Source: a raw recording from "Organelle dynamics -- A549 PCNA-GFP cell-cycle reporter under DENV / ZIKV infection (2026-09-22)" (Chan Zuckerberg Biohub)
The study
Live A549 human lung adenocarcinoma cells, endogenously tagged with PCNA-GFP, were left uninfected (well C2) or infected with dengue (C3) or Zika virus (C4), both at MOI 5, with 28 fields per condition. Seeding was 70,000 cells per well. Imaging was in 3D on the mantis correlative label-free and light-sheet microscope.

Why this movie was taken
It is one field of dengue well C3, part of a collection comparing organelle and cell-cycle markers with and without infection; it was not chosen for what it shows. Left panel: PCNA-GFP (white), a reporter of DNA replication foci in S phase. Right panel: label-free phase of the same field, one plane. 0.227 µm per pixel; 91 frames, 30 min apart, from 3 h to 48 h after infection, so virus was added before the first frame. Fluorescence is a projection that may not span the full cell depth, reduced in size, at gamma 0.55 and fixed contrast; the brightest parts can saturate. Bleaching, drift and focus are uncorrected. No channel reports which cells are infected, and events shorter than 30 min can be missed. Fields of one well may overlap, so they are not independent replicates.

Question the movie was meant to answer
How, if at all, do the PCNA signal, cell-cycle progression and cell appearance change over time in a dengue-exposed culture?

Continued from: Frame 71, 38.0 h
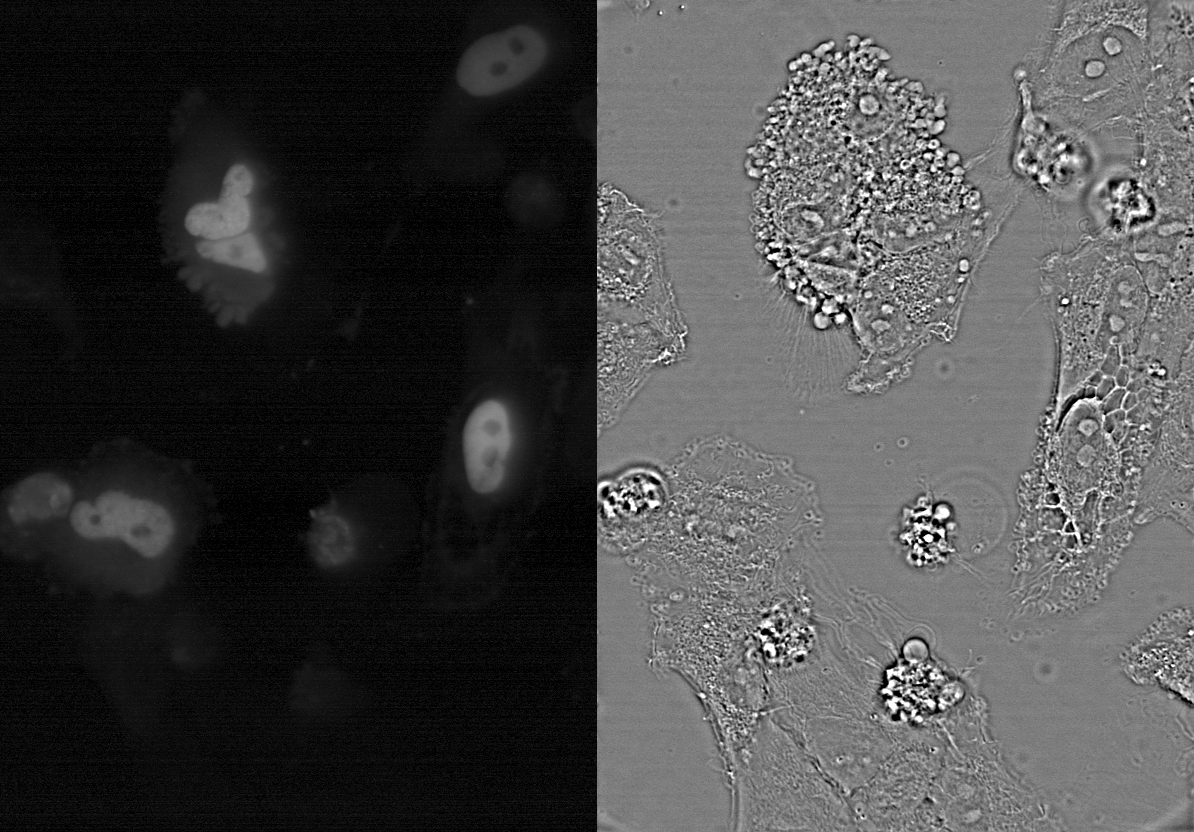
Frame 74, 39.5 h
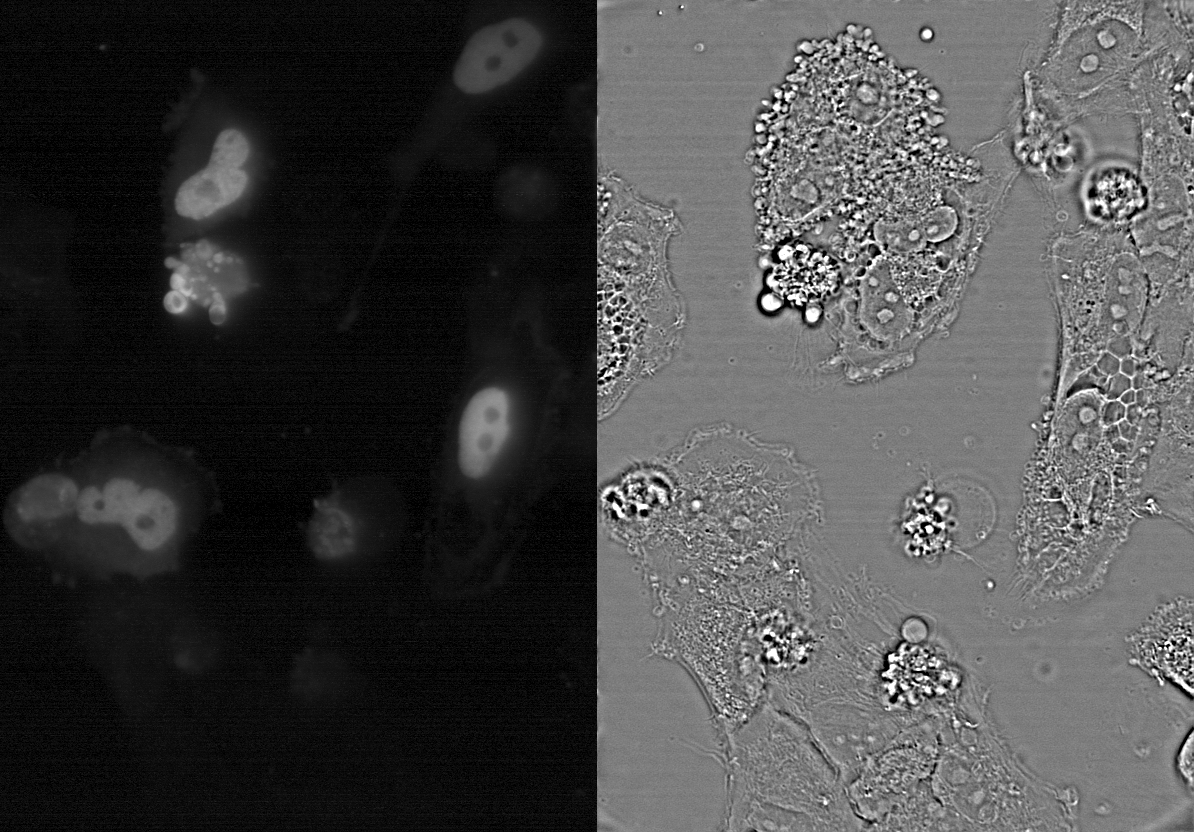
The upper tagged partner has now died, in the same order as the earlier tagged deaths. Its crumpled nucleus compacts at 38.5 h; by 39.0 h PCNA has spilled into the shrinking cell body and gathered in blebs at one side, and by 39.5 h only a refractile cluster of PCNA-rich globules remains. This strongly suggests apoptosis, with probable nuclear breakup within about an hour. Some globules are rims around dark cores, perhaps condensed chromatin or vacuoles excluding the clamp. PCNA retention again argues against early rupture.

Its lobed sister survives, confirming that they were separate cells. That nucleus straightens as its neighbour pulls away, so crowding probably contributed to its shape, but a constriction remains. It carries only a trace of mottling, while the left survivor's nucleus becomes more deeply lobed.

The right survivor keeps its honeycomb of vacuoles, now mostly on one side of a smooth, intact nucleus, so the swelling is not immediately lethal. A PCNA-dim cell at the left margin shows similar packing, so vacuolation is not confined to tagged cells; dengue's role remains unproven.

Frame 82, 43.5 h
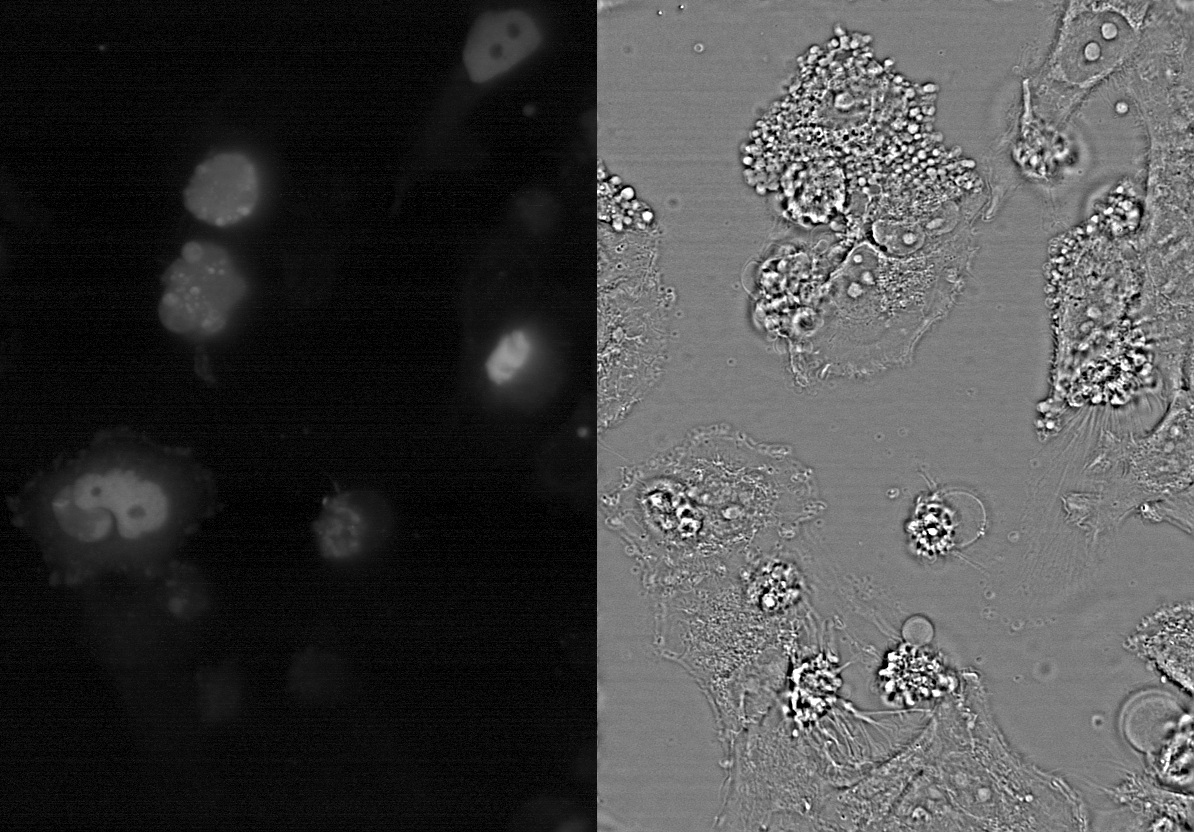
A tagged cell that had entered S phase is now dying too, so the link I raised between death and absent foci no longer holds. The lobed nucleus is intact at 40.0 h but shrunken and crumpled by 41.0 h, breaks into PCNA-rich globules by 41.5 h, and ends as a smooth sphere of mostly diffuse PCNA by 43.5 h. This apoptosis-like course began about 22 h after S-phase entry, with foci long faded and no mitosis.

The right survivor's honeycomb is largely gone by 41.5 h, with a few vacuoles left beside the nucleus and blebs spreading over the cell, while its nucleus stays smooth. Between 43.0 and 43.5 h the cell collapses, leaving retraction fibres, and its nucleus buckles. Vacuole loss therefore preceded contraction, but neither shows a dengue-specific mechanism. A PCNA-dim cell in the lower group became a ball of blebs by 41.0 h, and another at the lower right has ballooned.

From 40.0 h the corpse of the left survivor's sister lies within the survivor's outline, and the survivor's nucleus curves around it; engulfment is possible, but simple overlap would look similar.

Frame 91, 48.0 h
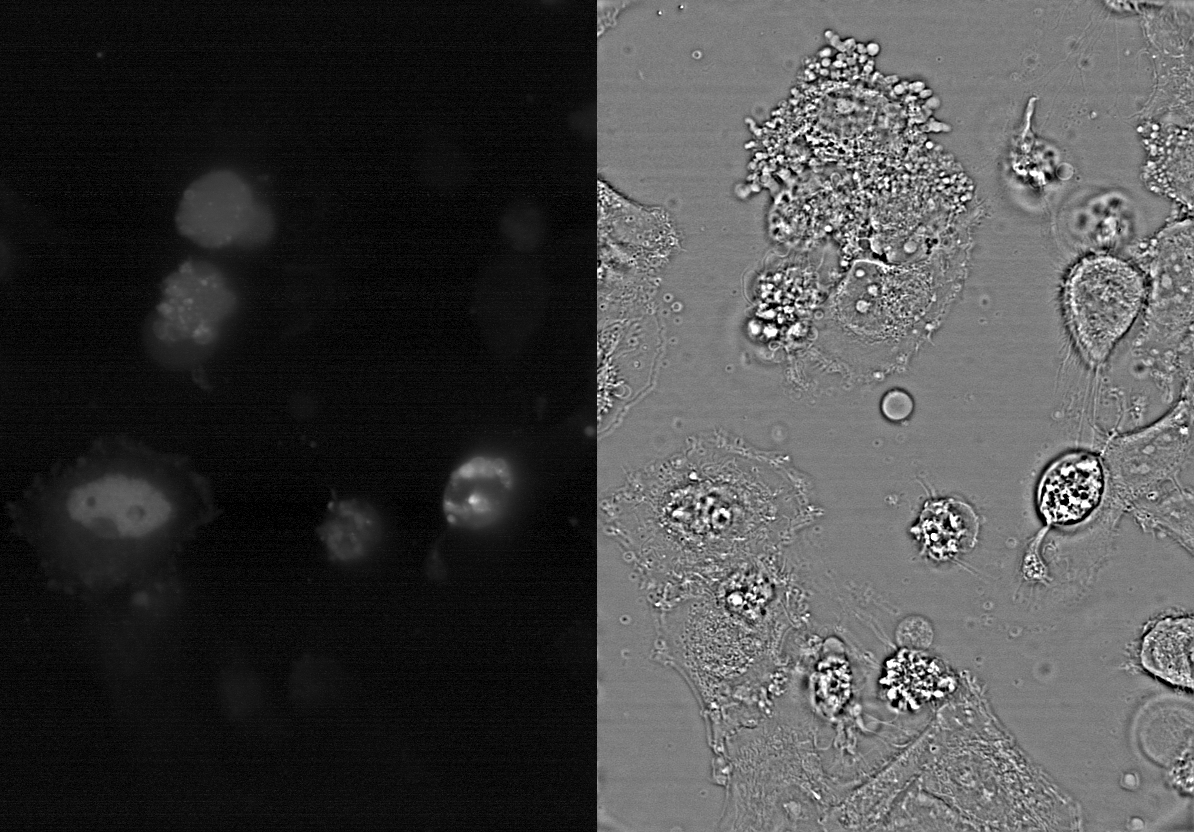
The right survivor has died in an apoptosis-like way without ever showing replication foci, so five of the six daughters followed from birth are now dead and none was seen to divide. Its nucleus crumples further by 44.0 h, PCNA lies in blebs and around a dark core by 45.0 h, and by 46.0 h the cell is a smooth, refractile oval that barely changes afterwards. PCNA-rich globules persist inside it, so the membrane has probably not ruptured fully. The lobed cell's corpse bulges by 48.0 h, perhaps beginning secondary swelling.

The left survivor stays spread, and its nuclear notch shallows as the sister's corpse, still lying over it, dims to little more than the cytoplasm. Digestion after engulfment or slow leakage would both fit. Its PCNA now looks mostly diffuse, so S phase may have ended or stalled.

A PCNA-dim neighbour rounds on retraction fibres between 47.0 and 48.0 h, probably entering mitosis. The tagged daughter at the upper margin, born near 16 h, migrates out of view after some 30 h alive without foci. Death thus dominates the closely followed lineages, but with no infection marker dengue cannot be assigned as the cause in any single cell.

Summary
PCNA clamps polymerases to replicating DNA, so in these A549 cells it forms foci in S phase, is diffuse in G1 and G2, and floods the cell when the nuclear envelope opens. Three tagged cells were already in S phase at 3 h. Their foci coarsened and disappeared, a G2 of roughly 1–2 h followed, and all had divided by 7.0, 8.5 and 10.5 h; a fourth tagged cell divided at the margin at about 16 h. Of the six daughters followed closely, only two showed foci, from 16.5–17 h (left pair) and 18.5 h (upper pair, lobed nucleus). Both sets of foci faded, and neither cell was seen to divide.

Death then dominated these lineages. Five daughters died with contraction, blebbing and PCNA-rich globules, starting near 21, 25, 38, 41 and 43.5 h; the lobed cell was among them. Most corpses kept PCNA for hours, but one lost about half as it ballooned at 33.5 h and nearly emptied its balloon by 37.5 h. PCNA-dim neighbours also died, although others divided, and one was probably entering mitosis at 48 h. One left daughter survived with mostly diffuse PCNA, and a tagged marginal daughter stayed focus-free for about 30 h.

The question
The movie answers this partly. It clearly shows what changed: S-phase foci at 3 h, completed mitoses by 10.5 h (one cell still rounded at 10.0 h), sister nuclei with and without foci at 23 h, and corpses around one tagged survivor at 48 h. Early exposure therefore did not block completion of S, G2 or mitosis, whereas later progression was poor.

Other fields of the collection support a link to the dengue well. In three uninfected fields tagged nuclei roughly doubled, daughters replicated and divided again, and corpses did not accumulate; two daughters followed there entered S about 7 h after birth and kept foci for about 15 h. Two other dengue fields showed similar later deaths and few newly replicating daughters. Imaging light alone is thus an unlikely cause. Reduced CDK4, CDK2 and cyclin B1 in dengue-infected A549 cells at 28 h would fit, although little death was evident then in that study [PMC3966871]. It remains one well per condition, the uninfected fields are more crowded, and no marker shows which cells are infected. Bleaching or focus could also hide weak foci, so late G1, G2 and stalled S are hard to separate.

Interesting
1. *Sisters chose different fates.* In the left and upper pairs, one sister entered S and the other did not. In other cells, inherited DNA damage and p21 can divert daughters into a prolonged G1. The divergence is clear, but its cause is a guess. A CDK2 reporter with p21 and 53BP1 staining, in mock and infected cells, would test it.

2. *Replication faded instead of finishing.* The lobed nucleus went from coarse clusters at 18.5 h to a fine mesh by 23 h, then a faint mottle from 28 h until it died near 41 h. Normally foci grow larger and brighter to the end of S [PMC5464964], as in the uninfected daughters. Forks may have been lost or stalled in mid-S; I am confident of the fading, less of the cause. EdU pulses with γH2AX and phospho-RPA staining would separate stalled S from G2.

3. *Vacuoles cleared before death.* The right survivor's perinuclear honeycomb, formed by 35.5 h, was largely gone by 41.5 h, and the cell collapsed by 43.5 h. An earlier vacuolated PCNA-dim cell instead divided at about 16.5 h, and uninfected cells can also carry vacuole-like bodies. The sequence is clear, but causation is weak. ER and endolysosome reporters, viral NS3 staining and a caspase inhibitor would test whether vacuolation marks infection or drives death.

